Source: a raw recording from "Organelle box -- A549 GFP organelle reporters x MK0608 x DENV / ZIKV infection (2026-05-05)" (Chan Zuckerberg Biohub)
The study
Live A549 human lung adenocarcinoma cells, each well carrying one GFP organelle marker (SEC61B, TOMM20 or G3BP1) and one mCherry virus reporter, are filmed with or without dengue or Zika virus, and with the viral replication inhibitor MK-0608 or its solvent DMSO.

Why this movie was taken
It is one of 10 fields of well G4, Zika virus plus DMSO (vehicle). The comparison wells with this marker are uninfected, with DMSO (G2) or 30 µM MK-0608 (G3). Top left: GFP-G3BP1, a stress granule marker (maximum projection, may not span the cells' whole depth). Top right: label-free phase, one plane. Bottom left: mCherry pAL17, a Zika translocation sensor; from general knowledge, not the record, such sensors are anchored in the endoplasmic reticulum and enter the nucleus once cut by the viral protease. Bottom right: merge, GFP green, mCherry magenta. Spinning-disk confocal, 0.353 µm per pixel. Only 4 frames, at 0, 6, 12 and 18 h after the first; filming began a few hours after virus was added, exact time and dose not given. Cells can move, divide or detach unseen between frames. Contrast is fixed, gamma 0.7, brightest parts can saturate; no bleaching, drift or focus correction. Fields of one well may overlap and are not independent replicates.

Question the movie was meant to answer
Do the distributions of G3BP1 and of the sensor, and the cells' appearance, change over 18 h in the Zika-infected well, and if so when and in which cells?

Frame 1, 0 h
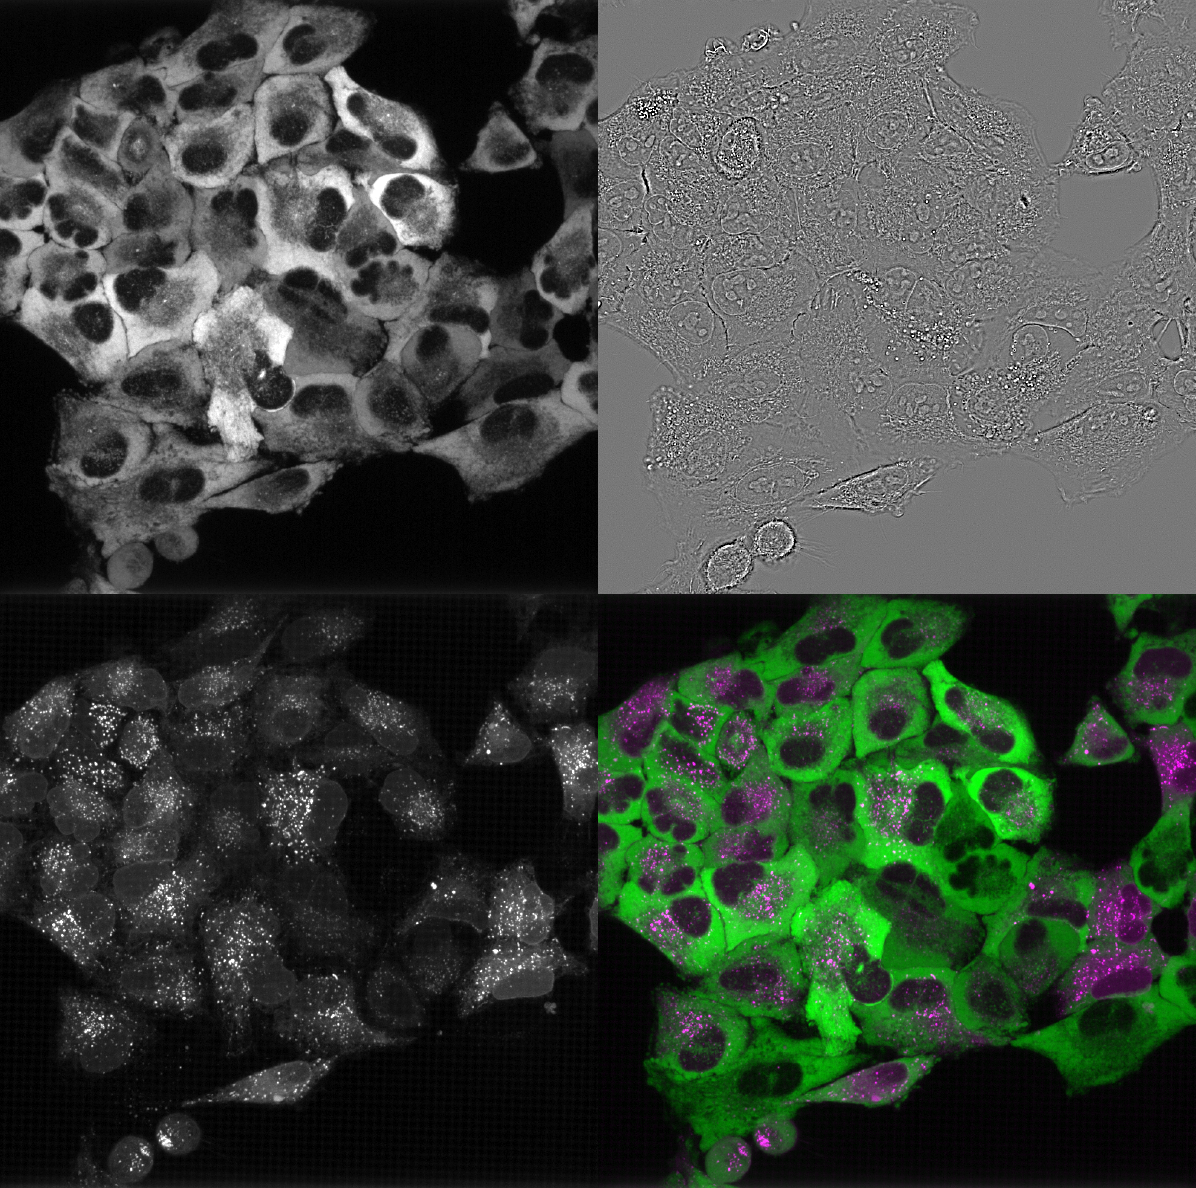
These A549 lung carcinoma cells form an epithelial island, and a few hours after Zika virus was added they show no clear sign of infection. G3BP1 is a cytosolic RNA-binding protein. When stress kinases such as PKR, which senses double-stranded RNA, stall translation, it condenses with untranslated mRNA into stress granules. In other cell types Zika suppresses this condensation (PMC5531678), so a lack of granules would not mean a lack of infection. The sensor reports a different step: once viral polyprotein is made at the ER, the viral protease should cut the sensor and release mCherry into the nucleus. Vehicle alone leaves replication unblocked.

GFP-G3BP1 is now diffuse through the cytoplasm and largely excluded from nuclei, at levels that differ between cells; the few tiny specks do not amount to a stress granule response. The sensor outlines many nuclei with a thin rim, as an ER-anchored protein should, but its brightest signal is in perinuclear puncta, perhaps because some mCherry collects in lysosomes or aggregates. Some nuclei already carry faint mCherry, clearest in a strong expresser at the island's right side. Uninfected fields show the same haze at this time, nuclei being about as bright as the cytoplasm around them, so this is mostly baseline rather than early cleavage. Most cells are flat and spread, several with lobed or multiple nuclei, while a few are rounded, from division or poor attachment.

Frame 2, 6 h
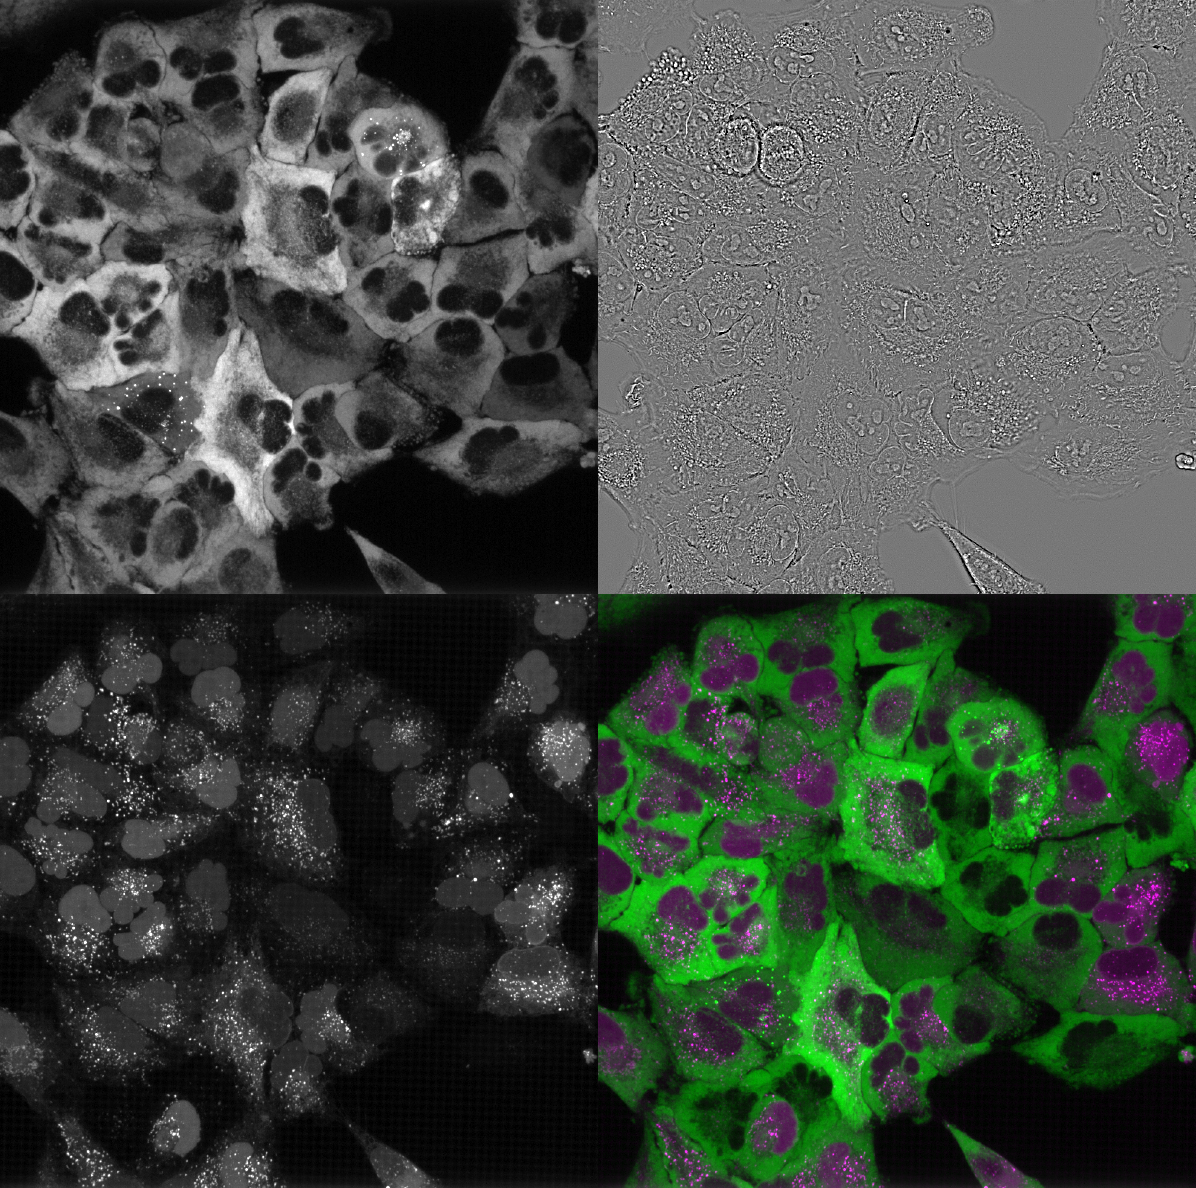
Between 0 and 6 h, many cells move mCherry into their nuclei, as expected if Zika polyprotein is now being made and its protease is cutting the sensor. Nuclei across the left and upper island, faint before, now fill evenly with mCherry, while the perinuclear puncta persist. In roughly a third of measurable nuclei mCherry is now over twice as bright as in the cytoplasm beside them. Almost no nuclei in uninfected fields reach this, so slow leakage does not explain the rise. Weak sensor expressers in the centre remain uninformative.

G3BP1 responds in far fewer cells. One cell at the lower left and one near the upper right edge now hold discrete bright granules, probably stress granules; PKR sensing viral RNA, or ER stress, could trigger them. Both also have some nuclear mCherry. A very bright neighbour of the second is coarse and clumped, perhaps a different form of stress. Most nuclear-mCherry cells keep G3BP1 diffuse, consistent with viral suppression or with granules that come and go unseen. Deeply lobed nuclei seem commoner; Zika's perinuclear replication membranes could indent nuclei, but some were lobed at the start and uninfected cells have lobed nuclei too. The island still proliferates: one of two rounded cells at the upper left has lost its G3BP1-free nucleus and shows a central plate in phase, so it is probably in mitosis. There is no widespread cell death.

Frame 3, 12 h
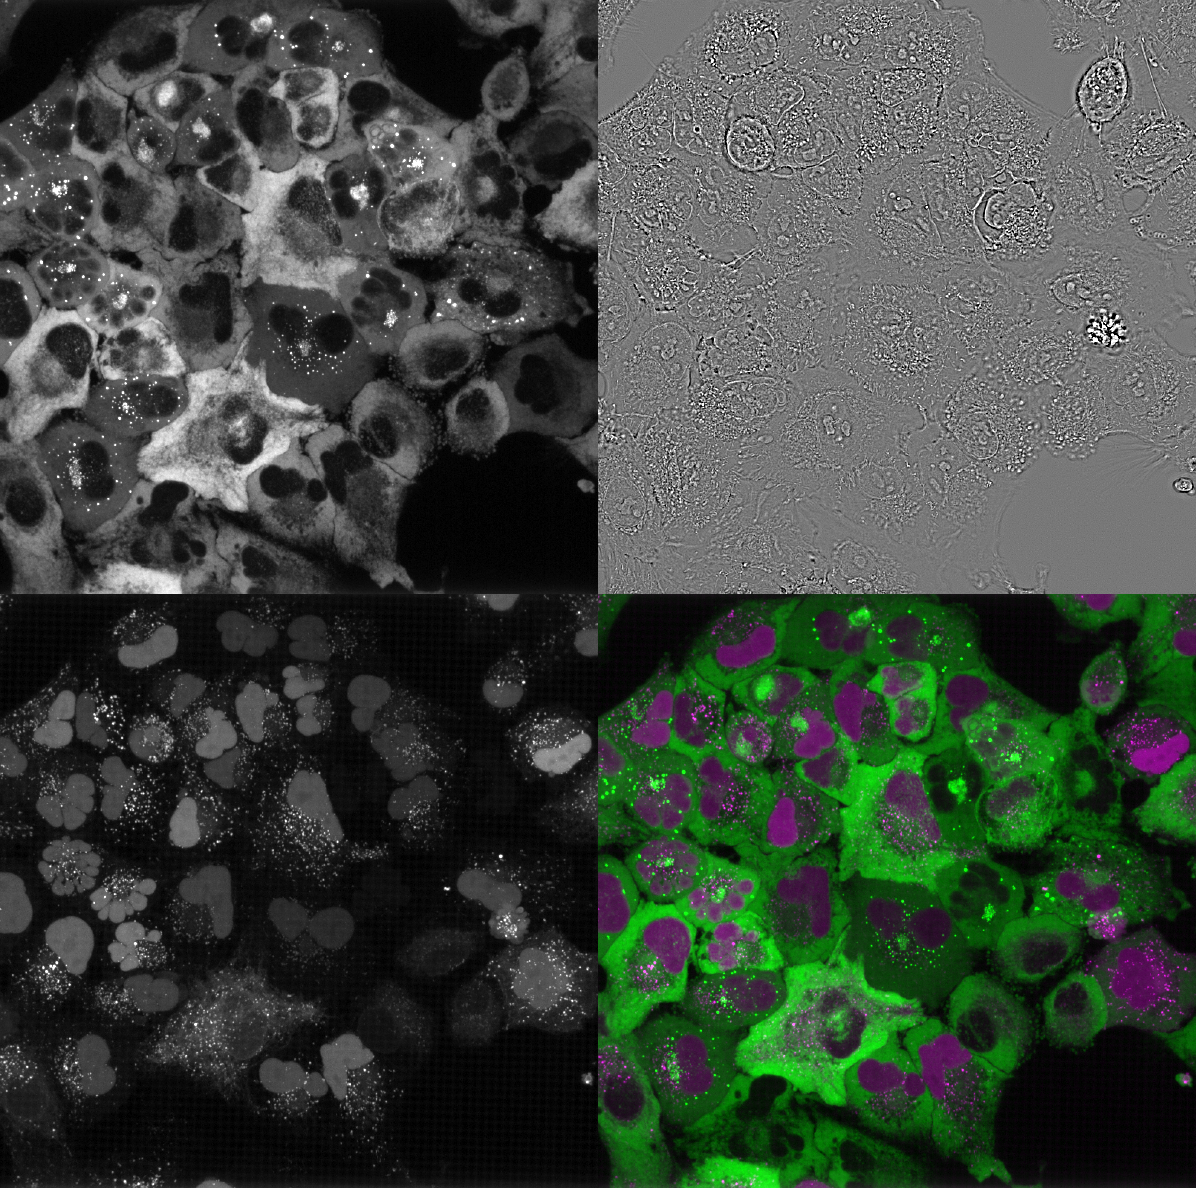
Between 6 and 12 h, G3BP1 condensation spreads from about two cells to well over a dozen across the island, so stress signalling now follows the sensor response. These cells hold scattered round granules and often a dense cluster beside the nucleus, commonly in its concavity. PKR sensing Zika RNA, or ER stress, would explain the scattered granules; the cluster could be the same, or G3BP1 gathering at perinuclear replication membranes. Uninfected fields show no such response at this time. The two earlier granule cells probably still carry granules, which suggests persistence or recurrence.

Nuclear mCherry also brightens, standing over twice the cytoplasmic level in about half of measurable nuclei, which fits continued sensor cleavage. A weak sensor expresser in the centre gains both nuclear mCherry and granules. The responses remain separable: several cells with bright nuclear mCherry, including strong G3BP1 expressers, stay diffuse, so G3BP1 abundance alone does not drive condensation. Some granule cells have too little sensor to judge.

Structural damage begins in a few cells. The coarse, very bright G3BP1 cell has rounded up around a crescent-shaped clear space, small clear spaces open at the rim of a bright cell on the left, and the upper granule cell contains small round vesicles; these are probably early vacuoles. Several nuclei on the left are now flower-shaped, perhaps indented by expanding perinuclear membranes, though lobing alone also occurs without virus. One shrunken, blebbed body suggests a death, but most cells remain attached.

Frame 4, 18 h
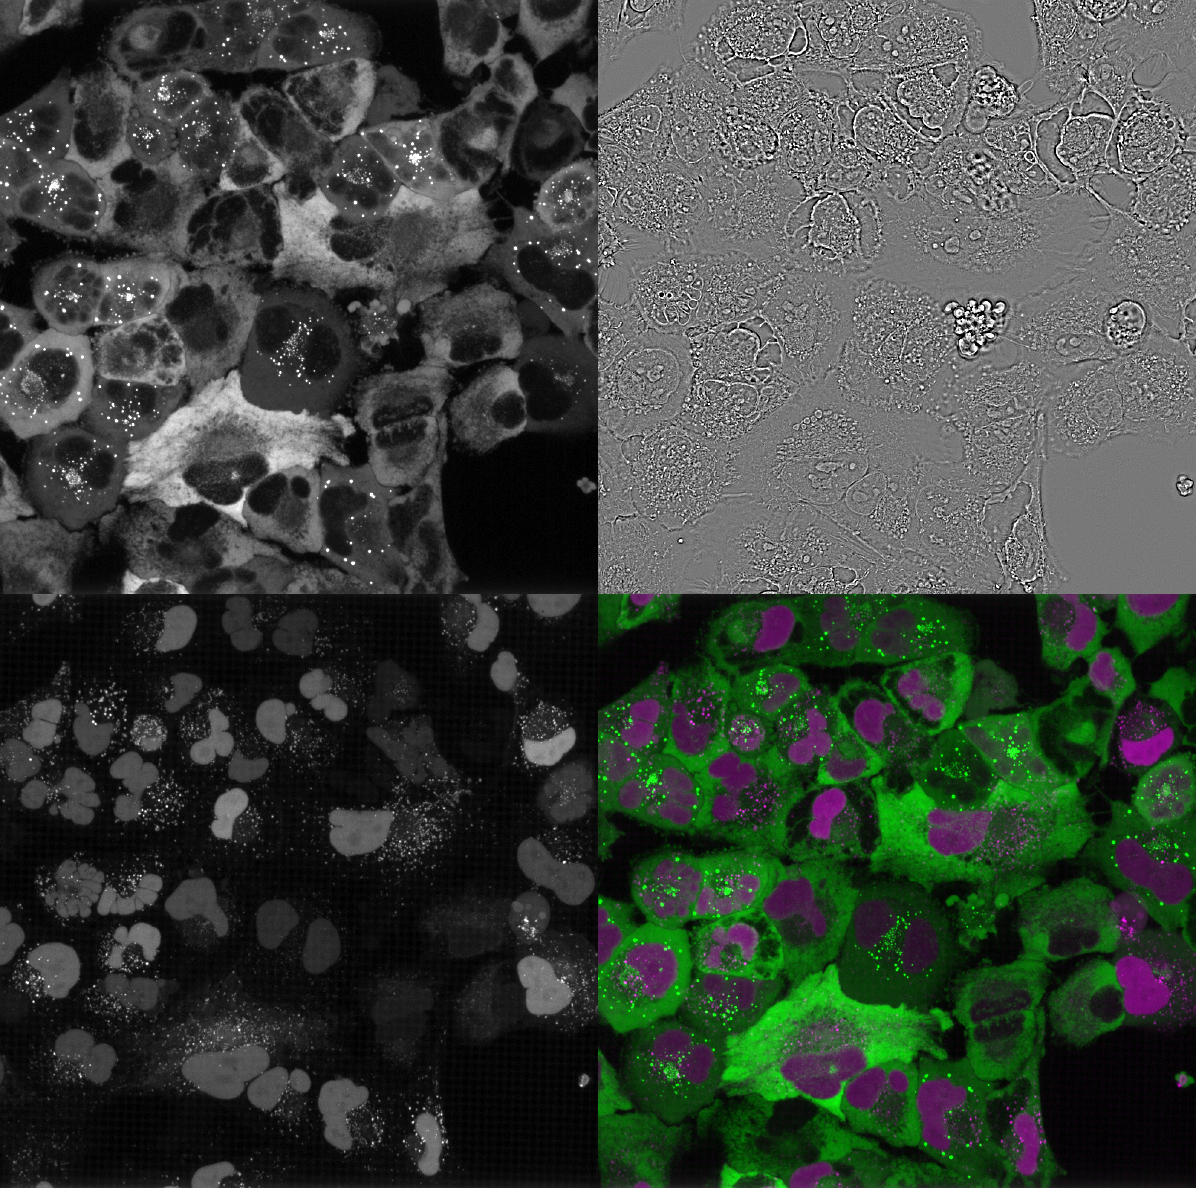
Damage that was confined to a few cells at 12 h now spreads through the island. Several cells, in the upper and left island, contain large spaces lacking both G3BP1 and mCherry around the nucleus or at the rim, bounded by sharp phase edges. These are probably vacuoles; in other studies Zika swells ER into such vacuoles before a paraptosis-like death (PMC6971992), though fluid between overlapping cells could look similar. Uninfected fields show none of comparable size. The vacuolated cells that can be followed back had no scattered granules at 12 h. Deaths also mount: a granule cell beside the central binucleate cell is gone, and a blebbed body still carrying G3BP1 specks lies there, probably its remains. The coarse, very bright G3BP1 cell can no longer be found in its place, and a few more rounded or shrunken granular bodies are scattered over the right half.

Sensor cleavage still recruits cells: the star-shaped strong G3BP1 expresser, whose mCherry was cytoplasmic at 12 h, now has a filled nucleus but diffuse G3BP1. Two nuclear-mCherry cells that were diffuse, at the left and lower edges, now hold granules, so some diffuse cells were delayed rather than resistant. Many older granules persist or have reformed, but some dense perinuclear clusters have loosened into fine dots, arguing against a fixed scaffold. One weak-sensor, granule-free cell appears to have just divided.

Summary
Zika makes its polyprotein at the ER, where its protease should cut the sensor and free mCherry to enter the nucleus. Viral RNA or ER stress can separately stall translation and condense G3BP1 into stress granules.

At 0 h, G3BP1 was diffuse, and the sensor was mainly in perinuclear puncta and a nuclear rim, with the faint nuclear haze that uninfected cells also show. By 6 h, many nuclei had filled with mCherry, but only about two cells held clear granules. By 12 h, nuclear mCherry was brighter, well over a dozen cells carried scattered granules, often with a dense cluster beside the nucleus, and the first probable vacuoles had opened in a few cells. By 18 h, many cells held granules, some clusters had loosened, and several cells had large probable vacuoles. At least two cells appear to have died, one by 12 h and another by 18 h, with more suspected.

The order fits viral protein production, then stress signalling, then damage, though the last two overlap. Cells passed through it at different times, and some strong G3BP1 expressers kept G3BP1 diffuse despite cleavage. Most cells stayed attached, one was probably in mitosis at 6 h and one had apparently just divided at 18 h.

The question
Yes, all three change. The sensor shifts between 0 and 6 h in many cells and continues to 18 h: nuclei at least twice as bright as the adjacent cytoplasm go from none to roughly 30%, 50% and 50% at 6, 12 and 18 h. The star-shaped strong expresser responds only between 12 and 18 h. G3BP1 condenses in a few cells by 6 h and in many, not all, by 12 h. Probable vacuoles begin in a few cells by 12 h and appear in several by 18 h.

Three uninfected fields, two with DMSO and one with MK-0608, show none of this: at most 3% of nuclei reach that ratio at any time, G3BP1 stays diffuse and no comparable vacuoles form. A second field of this infected well shows nuclear mCherry, granules and late deaths on the same schedule. Slow leakage and general culture stress are therefore unlikely, and infection is the best explanation, though this compares single wells. An infected well with MK-0608 would test dependence on replication. Weak sensor expressers cannot be scored reliably, and six-hour gaps hide exact onsets and granule turnover.

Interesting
1. At 18 h, vacuolated cells mostly lack discrete granules, although several have bright nuclear mCherry, and those that can be followed back had no scattered granules at 12 h either. Vacuolation and granule assembly may be alternative outcomes, perhaps set by viral load or G3BP1 suppression, although one granule cell held small vesicles at 12 h and granules could have come and gone between frames. Confidence is moderate for the pattern, low for the cause. Imaging every 15 to 30 minutes, then staining for viral RNA and phosphorylated eIF2α, would separate these.

2. Sensor puncta dim as nuclei brighten. Bright puncta also fall two- to fourfold in uninfected fields, so bleaching or another general change explains part of it, but the total number of detectable puncta falls by half or more only in infected fields. New sensor may be cut before it reaches lysosomes or aggregates. Confidence is low to moderate. A lysosomal dye, a protease-dead sensor control and an uncleavable sensor would test this.

3. Dense G3BP1 clusters often occupy nuclear concavities at 12 h, and some loosen by 18 h. They may be stress granules crowded there, or G3BP1 drawn to the perinuclear ER compartments where flaviviruses concentrate replication (PMC10754076). I am confident of the location, not the identity. Co-staining for dsRNA, NS3 and TIA1, plus cycloheximide, which should dissolve true stress granules, would distinguish them.

